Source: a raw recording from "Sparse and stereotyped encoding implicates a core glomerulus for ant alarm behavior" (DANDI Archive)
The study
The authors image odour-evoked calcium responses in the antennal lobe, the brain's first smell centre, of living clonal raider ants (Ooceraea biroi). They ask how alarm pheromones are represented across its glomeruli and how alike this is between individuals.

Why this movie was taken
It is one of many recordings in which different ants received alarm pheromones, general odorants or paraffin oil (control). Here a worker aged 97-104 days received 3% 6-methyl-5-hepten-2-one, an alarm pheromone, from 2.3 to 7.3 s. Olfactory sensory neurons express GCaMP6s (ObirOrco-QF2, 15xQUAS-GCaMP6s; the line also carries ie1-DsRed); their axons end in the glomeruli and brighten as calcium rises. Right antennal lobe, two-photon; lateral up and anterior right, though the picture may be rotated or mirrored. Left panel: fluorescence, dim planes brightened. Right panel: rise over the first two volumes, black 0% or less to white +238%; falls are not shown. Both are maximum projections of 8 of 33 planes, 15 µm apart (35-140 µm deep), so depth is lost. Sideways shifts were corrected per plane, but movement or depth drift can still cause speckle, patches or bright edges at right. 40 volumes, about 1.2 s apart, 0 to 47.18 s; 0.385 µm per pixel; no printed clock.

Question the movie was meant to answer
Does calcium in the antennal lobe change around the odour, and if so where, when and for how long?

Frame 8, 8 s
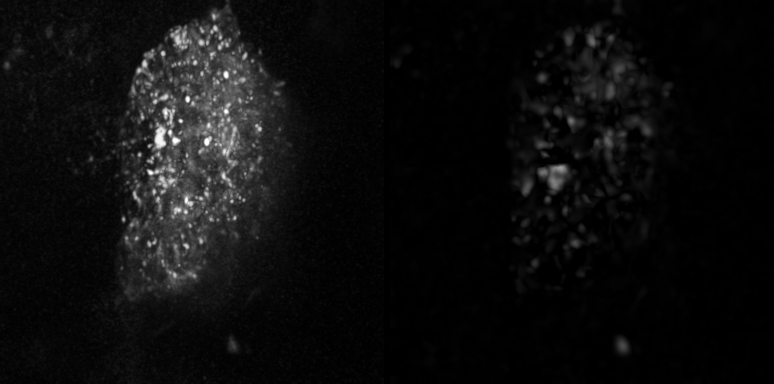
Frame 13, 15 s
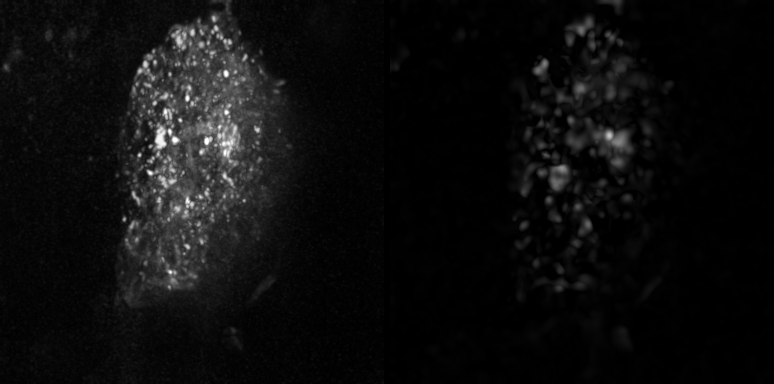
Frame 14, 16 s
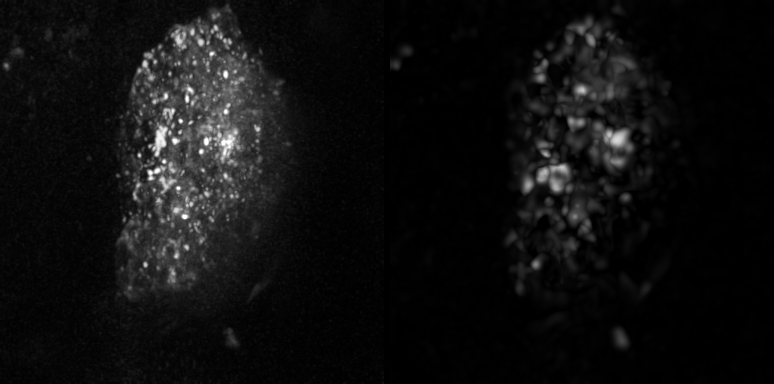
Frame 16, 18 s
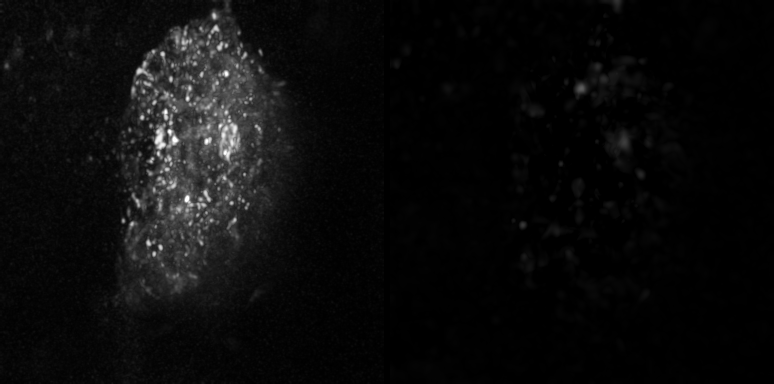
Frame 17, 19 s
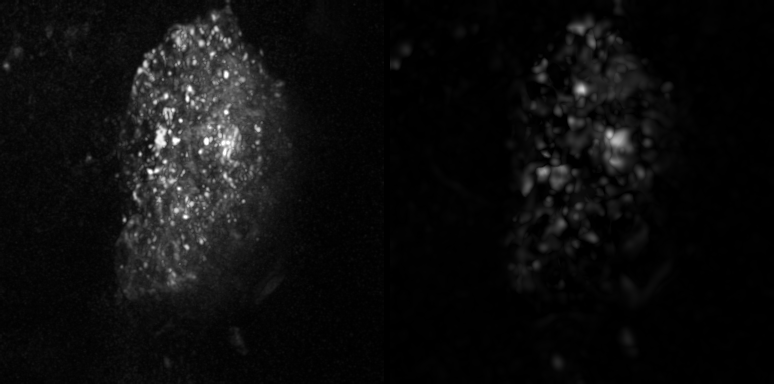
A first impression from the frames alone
A glomerulus gains calcium only after the alarm pheromone ends, with its outline unchanged. Frames: the rise map shows a broad soft patch here at 12 s and still at 18 s. Both are volumes in which the first mid-lobe patch is absent and the resting puncta are nearly realigned. Raw GCaMP6s shows the same oval, brighter than at 0 s. Known: odour valves and GCaMP6s add a lag, but sensory input usually starts within a volume or two of odour arrival. Inference: sensory terminals with slow or lingering drive, or disinhibition of the terminals after the odour. A small local drift is the main alternative.

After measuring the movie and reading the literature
A pheromone response that starts late and lingers
In one ant, a single scent-processing cluster began to brighten about 1-4 seconds after the valve for an alarm pheromone closed and stayed bright to the end of the recording, in 2 of 2 trials of that odour and in 0 of 1 trial of a related one; given the usual delays in this preparation it is best read as a slow odour response, though no blank trial was available to prove that the odour caused it.

Odours reach an ant's brain through sensory axons that end in glomeruli. The first reader saw one oval glomerulus brighten only after a 5 s pulse of 6-methyl-5-hepten-2-one. Three decisive tests could not be run: blank (paraffin oil) trials, the raw planes, and odour timing at the antenna. What follows is limited by that.

The brightening is real. The movie drifts in depth, and after about 20 s most bright patches in its rise map are unsafe. I therefore compared each late volume with the early volume whose surrounding puncta matched best, leaving the oval out. At 10.9-14.5 s the oval was 23-44% brighter while the lobe was flat or falling. Against the first two volumes the gain is smaller, 12-16% at the aligned volumes.

It occurs in 2 of 2 trials of this odour in this ant. The second recording is steadier: the oval is flat while the valve is open, starts to rise at 8.5-9.7 s, reaches half its rise at about 12 s and holds near +50%. It occurs in 0 of 1 trial of 4-methyl-3-heptanol in the same ant, and depth matching shows that drift is not hiding it there (-11 to +7%). Two other ants given the same odour do not settle whether this is shared: one late riser lies at a similar position but drifts, the other is clean but not in a matching place. Every movie has some strongest late patch.

'After the odour ends' is the weaker half, because it uses the valve clock. 3-hexanone in another ant reached half-rise at 7.3 s and peaked at 9.7 s. The group's later paper takes frames 1-5 as baseline, because responses are not typically seen before then, and frames 9-14 as peak; here that is 9.7-15.7 s, after valve closure. Late signals are therefore ordinary in this preparation. This oval is later still and persists to the end, but the comparison odours differ in concentration, ant or stability, so the extra delay is not firmly measured.

My best explanation is a slow, persistent sensory response to this compound in one glomerulus of one ant (about 65%). Spontaneous or airflow-driven activity (about 18%) needs blank trials to exclude. A true off-response (about 12%) is a known class in fly sensory axons (PMC5960692). Drift or projection alone is unlikely (about 5%). Brightening is seen; its cause and mechanism are inferred. The source paper could not be opened, so it may already plot this trace.

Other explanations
1. Spontaneous activity, arousal, or airflow response: about 18%. For: three trials in one ant, no blank. Against: same glomerulus and similar latency in 2 of 2, none in 0 of 1 with the other odour; the companion Methods say ants were first confirmed to have a constant baseline with paraffin oil, but that trial was not seen here.
2. True off-response (rebound, or release from inhibition): about 12%. For: no rise while the valve was open in 2 of 2 trials. Against: other responses are late too; it is a 10-15 s ramp; the dip in the main movie occurs in misaligned volumes and is -4 to +1% in the repeat. True odour end unknown.
3. Depth drift, projection or baseline effects as the sole cause: about 5%. For: main similarity falls to 0.3-0.4 after about 20 s, the late rise map is widely patchy, and part of the main gain depends on which early volumes are used. Against: matched volumes and the steadier repeat.

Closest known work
PMC5960692 (opened, passages) is the nearest result: fly sensory axons show on, off and prolonged calcium responses (medians 25, 44 and 27% of glomeruli) with odour-specific post-odour patterns. Same: activity in sensory axons after a stimulus. Differs: fly, 10 s odours, most positive responses back to baseline within 20 s.
PMC11265976 (opened, passages): same ant line and procedure, sparse glomerular pheromone responses measured at frames 9-14, and a slower decline to 3-hexanone in one glomerulus of old ants. Differs: no late onset to 6-methyl-5-hepten-2-one in the passages read.
Abstract only: PMC6581506 (sustained calcium in fly sensory terminals); PMC13733831 (opened, but only the abstract was available: spontaneous activity in pupal ant sensory neurons).
Left as possibly new: one glomerulus in one ant with a slow rise to this compound that outlasts the valve by over 30 s.

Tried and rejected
Raw rise map after frame 18 as evidence: rejected, many patches appear as alignment is lost. Inhibition during odour: not supported, the main dip lies in misaligned volumes and is absent in the repeat. Whole-lobe brightening or bleaching: ring and lobe are flat or falling. Saturation: at most 8% of oval pixels. Drift hiding a rise in the other-pheromone trial: depth matching still gives none. Same glomerulus in other ants: withdrawn as a claim after the position test gave 17.5% for the cleaner ant. Automatic onset in the main movie: unreliable. One script crashed part-way and was rerun.
Projection: the movies show 8 of 33 planes, 15 um apart, as a maximum, so a shift in depth can swap which structure is seen; frames were not averaged in time. This could produce patches like those after frame 18, and probably inflates the oval there. It is an unlikely source of the rise in matched volumes, but a small shift confined to this glomerulus cannot be excluded without the raw planes.

